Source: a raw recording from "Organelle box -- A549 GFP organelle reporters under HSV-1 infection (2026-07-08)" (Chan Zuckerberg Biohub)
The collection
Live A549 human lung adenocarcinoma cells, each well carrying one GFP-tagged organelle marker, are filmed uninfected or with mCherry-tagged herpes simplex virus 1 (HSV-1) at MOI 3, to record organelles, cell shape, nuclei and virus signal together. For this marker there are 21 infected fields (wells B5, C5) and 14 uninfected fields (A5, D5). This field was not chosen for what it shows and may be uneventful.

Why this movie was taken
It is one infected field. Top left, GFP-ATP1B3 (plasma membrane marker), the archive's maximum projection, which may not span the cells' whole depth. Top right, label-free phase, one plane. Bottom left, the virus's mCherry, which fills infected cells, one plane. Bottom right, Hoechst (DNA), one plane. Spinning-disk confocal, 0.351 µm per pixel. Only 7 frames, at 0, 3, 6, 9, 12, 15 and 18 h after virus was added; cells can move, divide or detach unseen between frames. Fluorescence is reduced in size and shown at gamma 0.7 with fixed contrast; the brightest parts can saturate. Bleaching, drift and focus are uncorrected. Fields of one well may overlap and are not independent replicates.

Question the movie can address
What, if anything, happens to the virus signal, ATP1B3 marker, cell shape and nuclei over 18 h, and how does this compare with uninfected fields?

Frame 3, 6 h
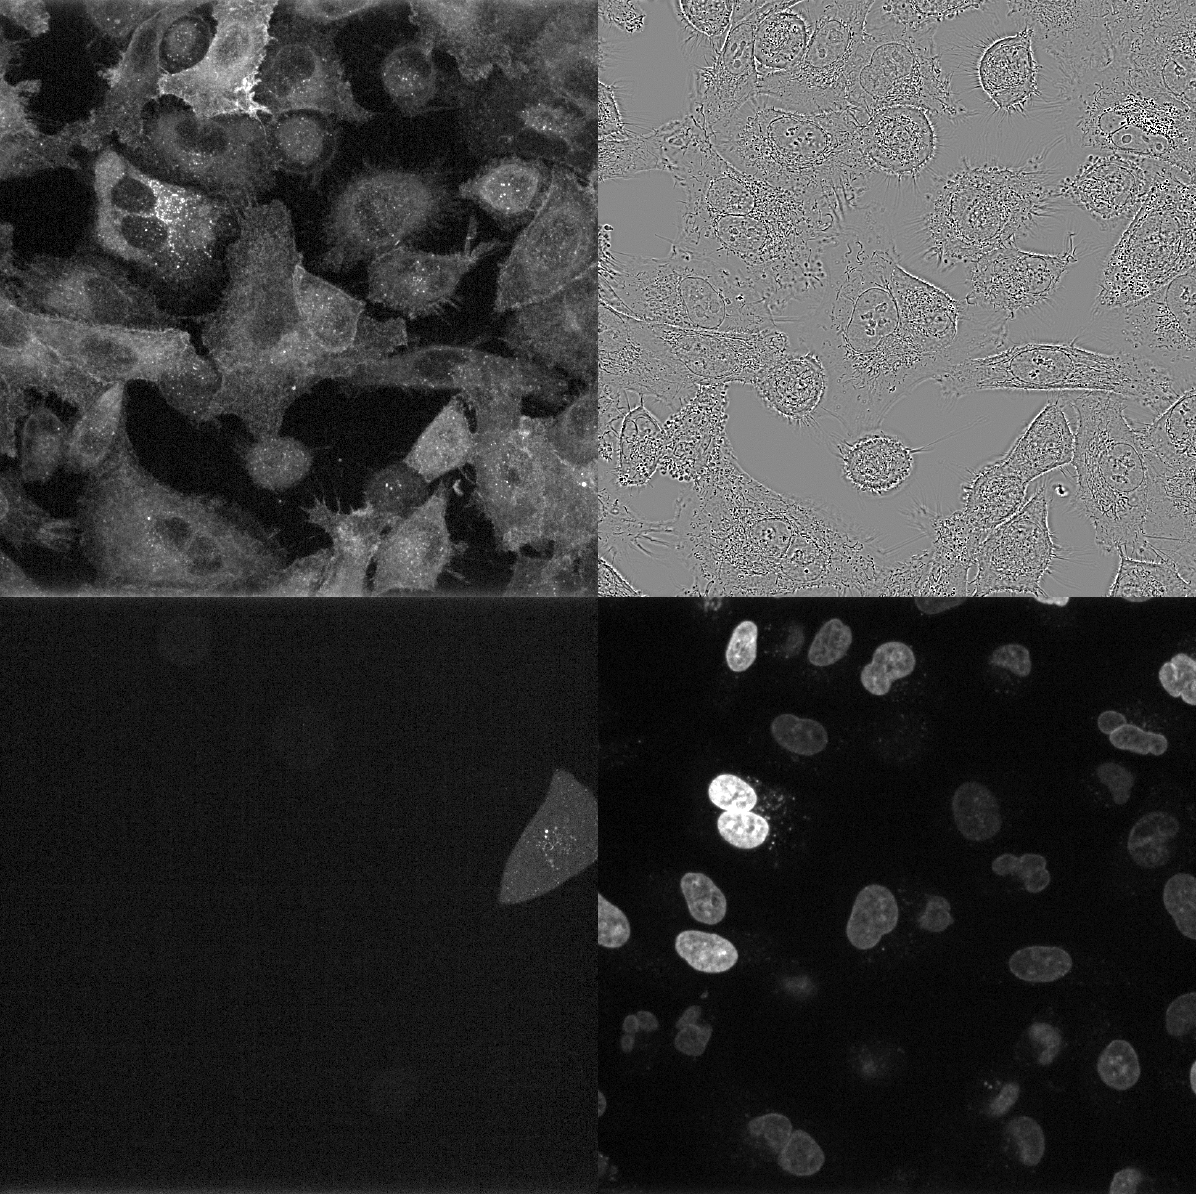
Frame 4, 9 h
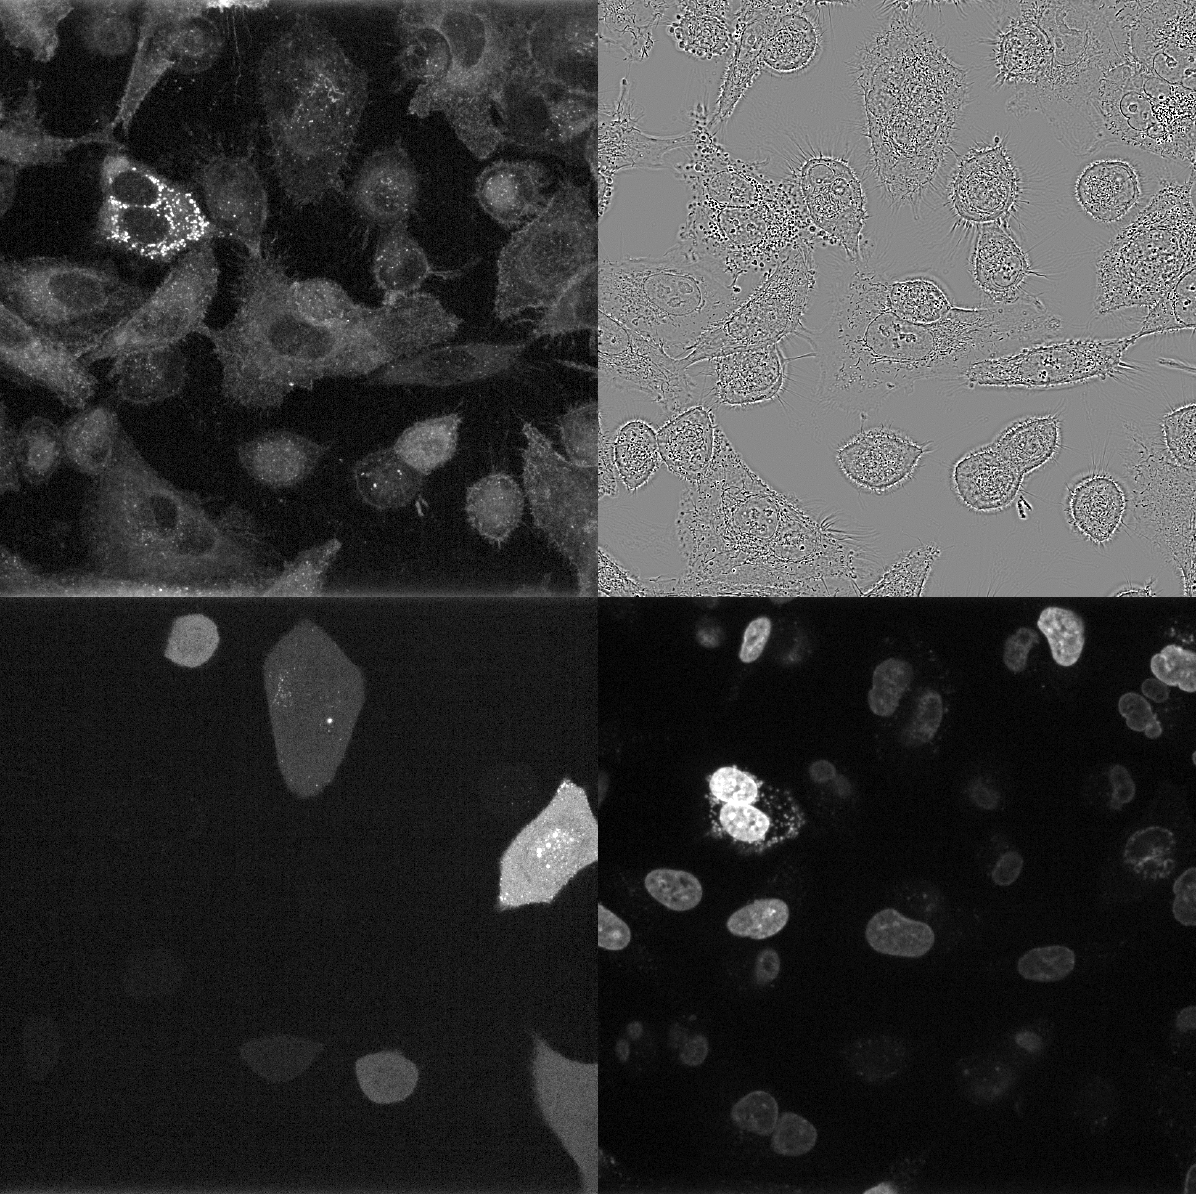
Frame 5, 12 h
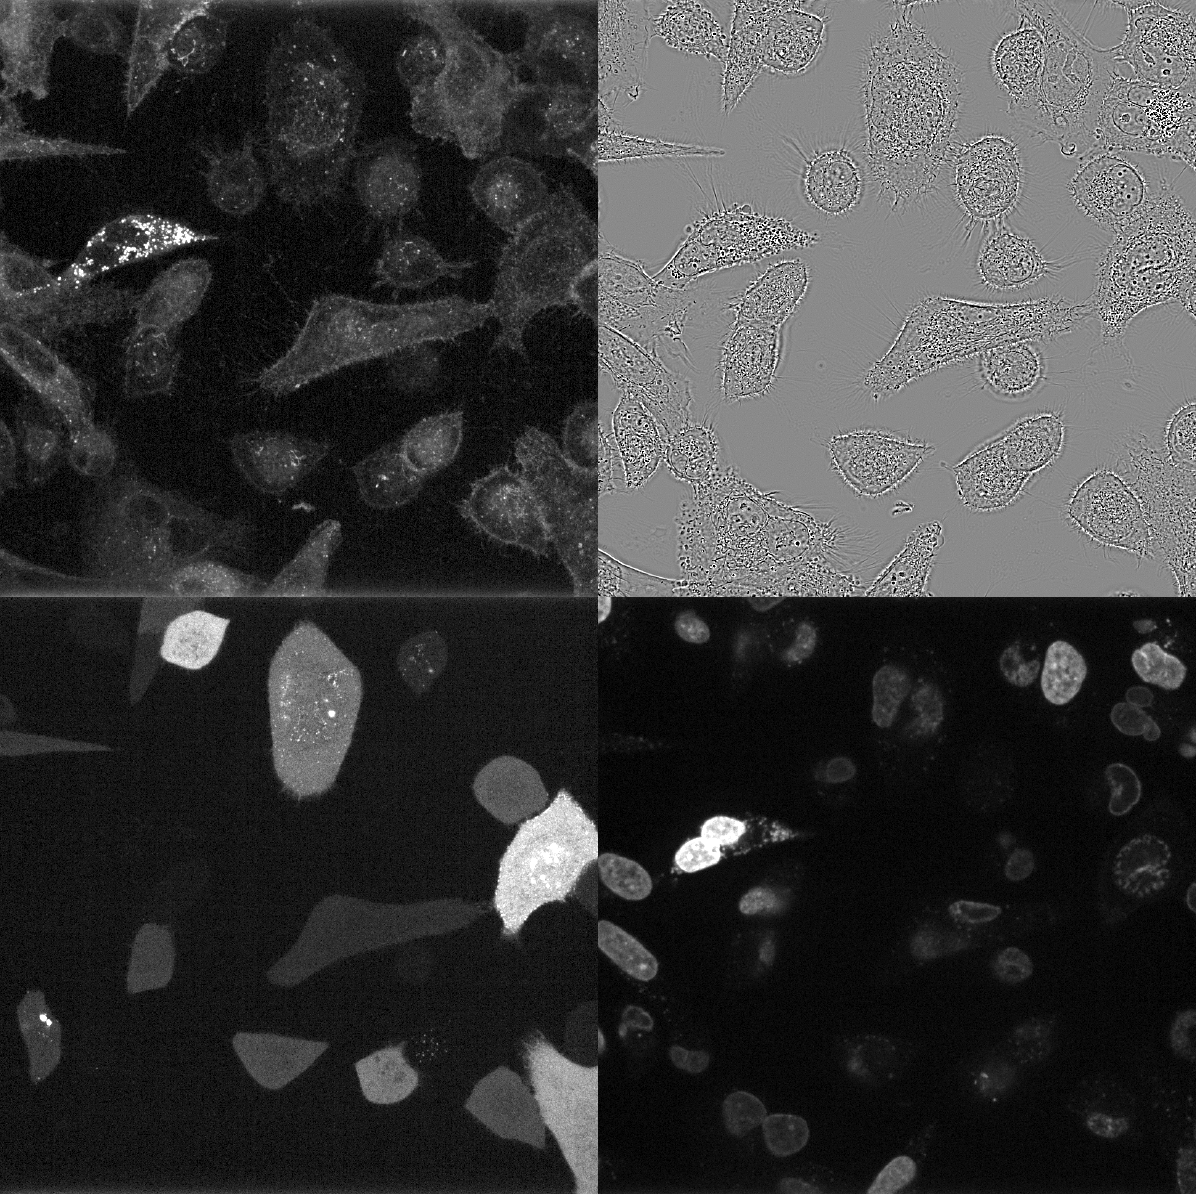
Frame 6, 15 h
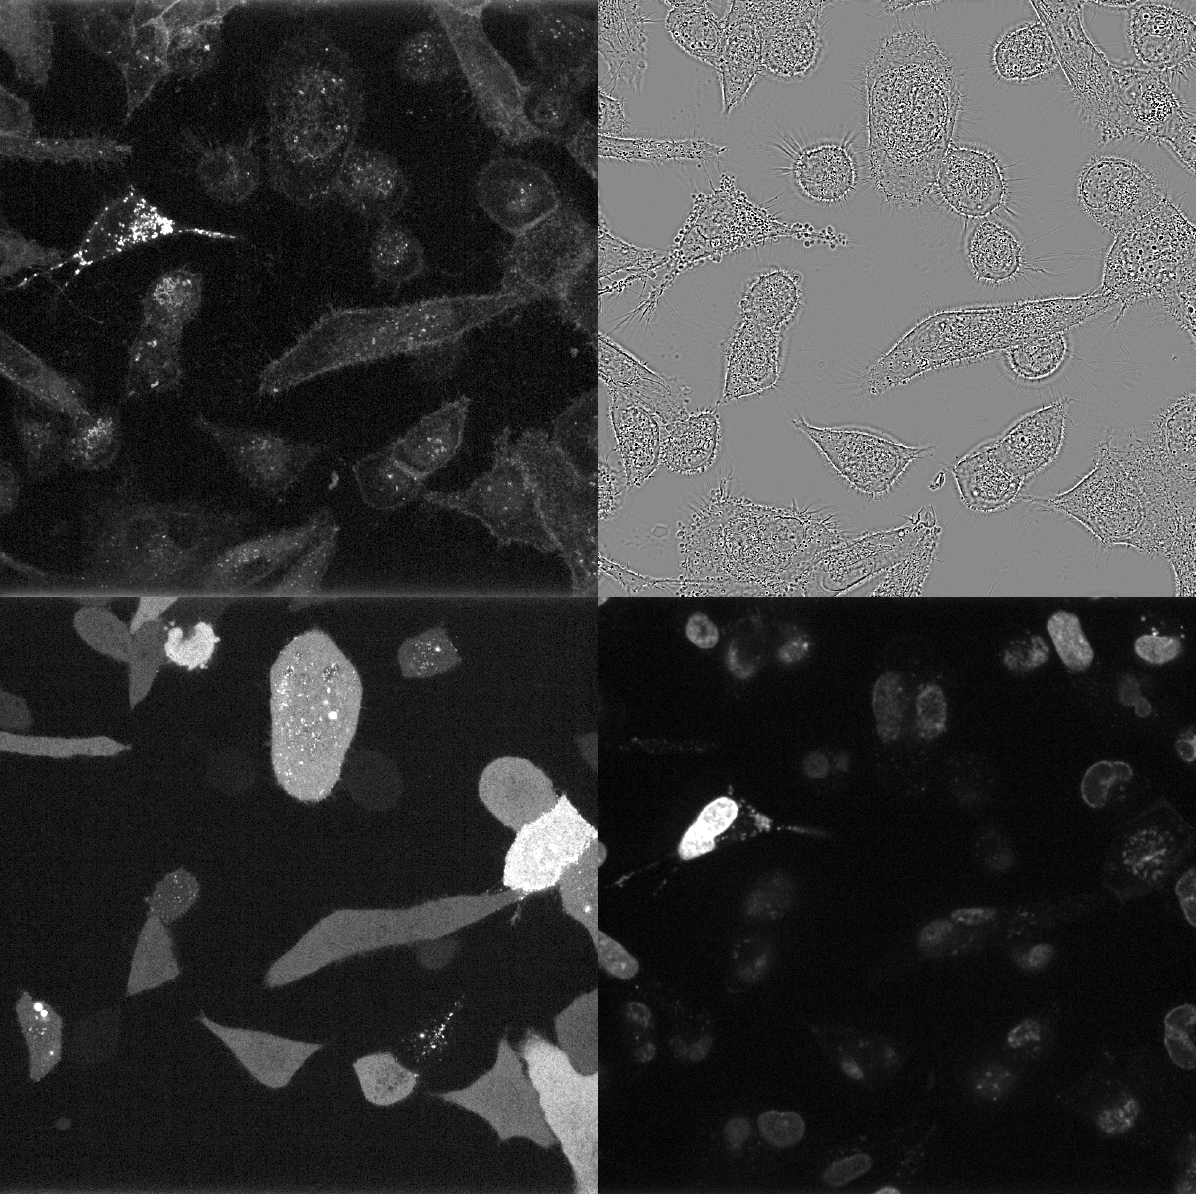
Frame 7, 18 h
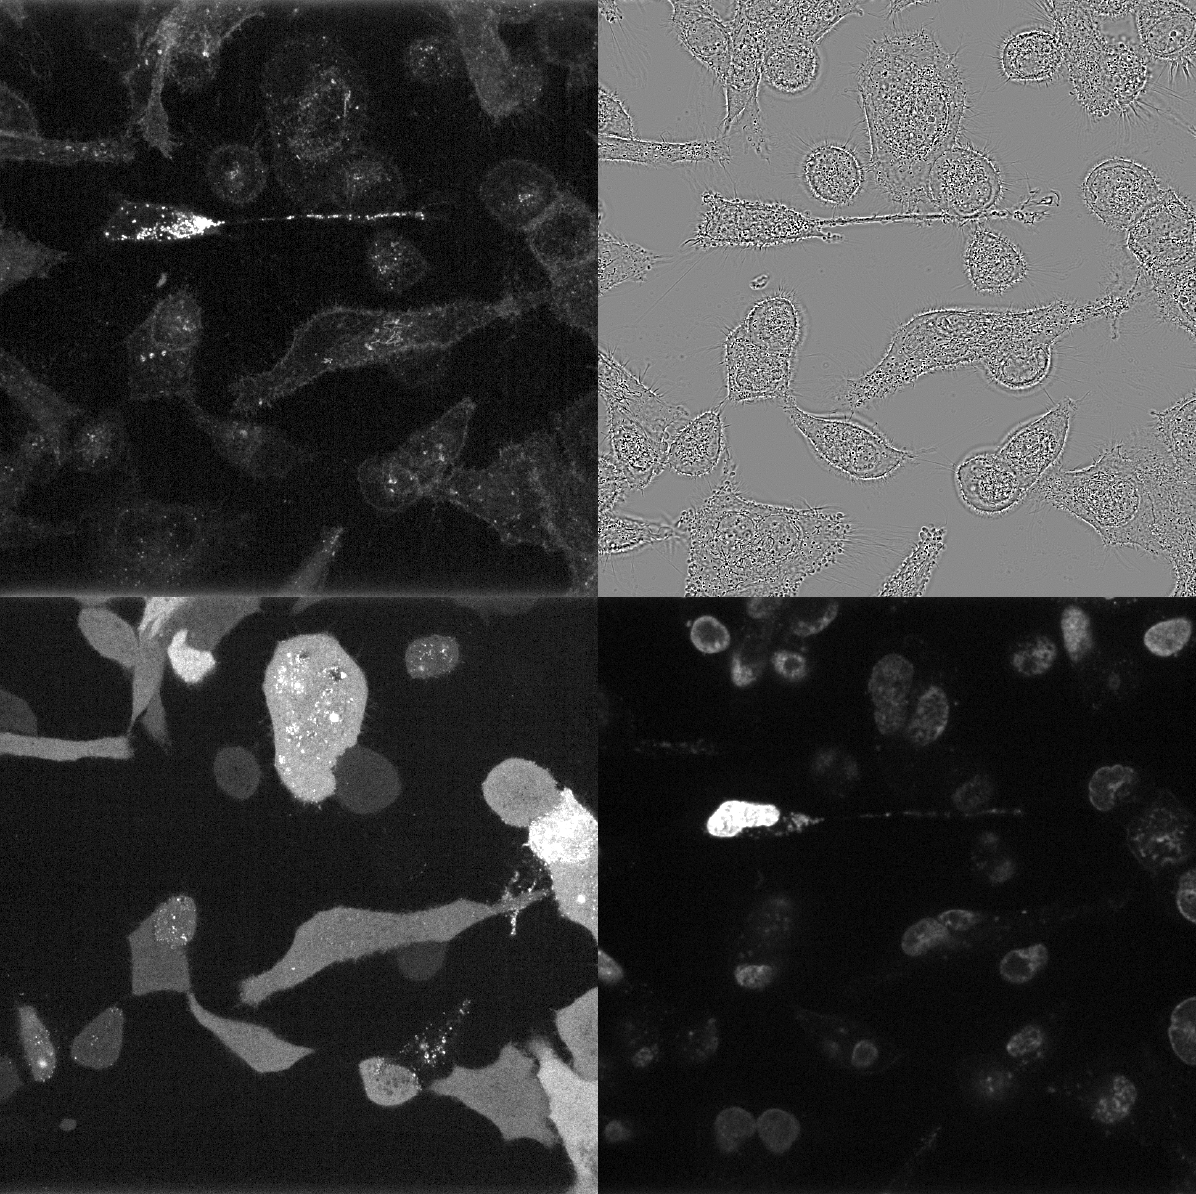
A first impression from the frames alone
A dark cell draws out a long beaded process carrying both ATP1B3 and Hoechst puncta. Seen: the cell narrows at 12 h, has beaded processes at 15 h, and at 18 h has one straight process spanning roughly a third of the field. Phase also shows the process, and Hoechst puncta follow the same line as the ATP1B3 beads. Inference: endolysosomes may be moving into or trapped in a thin process, or the process may be a trailing retraction fibre or a bridge to distant cells. This is unusual because organelle-like cargo, not just membrane, extends far from the soma of a cell without detectable viral expression. Frames 3 h apart cannot separate active extension from a tail left by movement or retraction.

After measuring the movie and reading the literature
Virus-dark cell draws out a bead-filled arm
In a dish of herpes-infected lung cells, one cell with no spread-out virus signal had, within one three-hour gap between pictures, a new arm 70 to 80 micrometres long over bare ground, holding small dots that carry both a surface-protein marker and the DNA dye; what the dots are was not tested.

What cannot be tested comes first: there is no lysosome marker, no cytoskeleton label, no z-stack, no viral antigen stain, and frames are 3 h apart. Bead identity, bead movement and cause are therefore inference.

What is seen concerns one cell. It is a binucleate A549 cell in an HSV-1 well, already odd at 0 h: the brightest Hoechst in the field and 12 extranuclear Hoechst puncta, 11 with GFP. Diffuse mCherry stays at background in 7 of 7 frames. That means no detected reporter, not proof of no infection.

Between 12 and 18 h the cell narrows and draws out a process. At 18 h the beads reach 70 µm and the phase outline 82 µm from the soma. Of 19 GFP beads, 15 also carry Hoechst; the two profiles correlate at 0.73 unshifted against at most 0.36 shifted. Debris is effectively excluded. Single-plane phase and Hoechst show the same line, so GFP projection did not create it.

The first reader could not tell extension from a tail. The track was bare at 15 h, the tip then appeared about 73 µm farther on, and the nuclei moved about 12 µm. Outgrowth is the best reading for this one process; an unseen excursion or a process out of depth at 15 h is not excluded. The tip ends about 8 µm short of the next cell in the phase plane, so a bridge is not supported. The opposite tails at 15 h, gone at 18 h, look like retraction fibres.

Several results weaken the surprise. Double-positive puncta occur in 6 of 6 movies, uninfected included. In the same field 24 of 48 bright GFP spots elsewhere also carry Hoechst, and an uninfected field has more at matched GFP. A reporter-positive elongated cell in this field has Hoechst puncta along its length too. Two mCherry spots lie on the process line, none on three parallel lines; one sits on a bead, so autofluorescence or taken-up virus is possible. My first bleed-through argument was not brightness-matched; the matched test argues against a fixed bleed-through but is limited by saturation.

Infected fields held 18 mCherry-dark of 101 nuclear objects at 18 h; I saw one such process, and none in five other movies, with weak detectors. Nothing links it to resisting infection.

The nearest opened paper shows long vesicle-bearing A549 protrusions after HGF (PMC10427768); lysosome-bearing ones are known with an alphaherpesvirus kinase (PMC13232226). What remains new is the single instance.

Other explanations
1) Trailing tail after an unseen excursion, or a process lifted out of the imaged depth at 15 h: about 13%. Bare track and little soma movement speak against it; 3 h frames cannot exclude it. The short left-hand beaded tails at 15 h, gone at 18 h, do look like retraction fibres.
2) Tunnelling nanotube or bridge: about 10%. A549 makes them; here the tip is about 8 µm short of the next cell in one plane. Contact with the round cell it passes, or out of plane, is untested.
3) Outgrowth with other cargo (autofluorescent granules, other vesicles, membrane swellings): about 13%. One bead has a clear mCherry-channel spot, fitting broad autofluorescence or taken-up viral material; most beads do not.
4) GFP bleed-through making the Hoechst beads: about 3%. My first test was confounded by unequal GFP brightness. With GFP matched, median Hoechst is 0.7-15.4 across fields and 8.5 here, so no fixed bleed-through fraction fits. Beads exceed the match in 5 of 6 fields, not in A5_8. GFP saturation limits the ratio.
5) Debris beside the process: <1% (zero-lag correlation on one line in three channels).
Overlay on any of these: infection-driven projection in a reporter-negative cell, about 10%. No positive evidence beyond two point mCherry spots.

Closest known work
Nearest: PMC10427768 (opened at passages): HGF makes A549 cells elongate and form thin protrusions up to hundreds of µm, carrying vesicles and mitochondria. Same: cell line, length scale, vesicles inside. Differs: HGF, cell-connecting; lysosomes mentioned only as possible cargo.
PMC13232226 (preprint, opened at passages): spontaneous TNTs in about 5-10% across several cell types including A549; pseudorabies US3 induces TNTs with LysoTracker-positive cargo; those with microtubules average about 35 µm. Differs: bridges; here the tip looks free and no tubulin or LysoTracker was imaged.
PMC13059447 (opened at passages): pseudorabies makes >100 µm filaments in infected neuronal cells, absent in uninfected controls. Differs: virus, cell type, infected cells.
PMC5850386 (opened at passages): review of US3/PAK projections in alphaherpesvirus infection.
PMC5058737 (opened at passages): Arl8b sends lysosomes outward; knock-down shortens cells. Differs: prostate cells, no virus.
PMC8283768 and PMC5381900 (listings only): Na,K-ATPase beta endocytosis; Hoechst efflux by ABCG2.
Left as new: only the instance, a reporter-dark cell in an HSV-1 well with double-positive beads in a free-ended process (n=1).

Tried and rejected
Thin-process detector from phase texture: failed its positive control (missed the target); its counts are not used.
Puncta-away-from-bodies detector: only 3 of 7 detections at 15 h and 2 of 5 at 18 h lie on the target; 0-3 per frame in other movies, not all inspected individually. Not proof of absence.
First bleed-through test: withdrawn as stated. GFP was not matched (75-82 vs 55-63) and the 90th percentiles of Hoechst were alike (about 12 in both groups); replaced by a check.
Hoechst-panel drift estimate: unreliable, dominated by moving saturated nuclei.
Rejected: aligned debris.

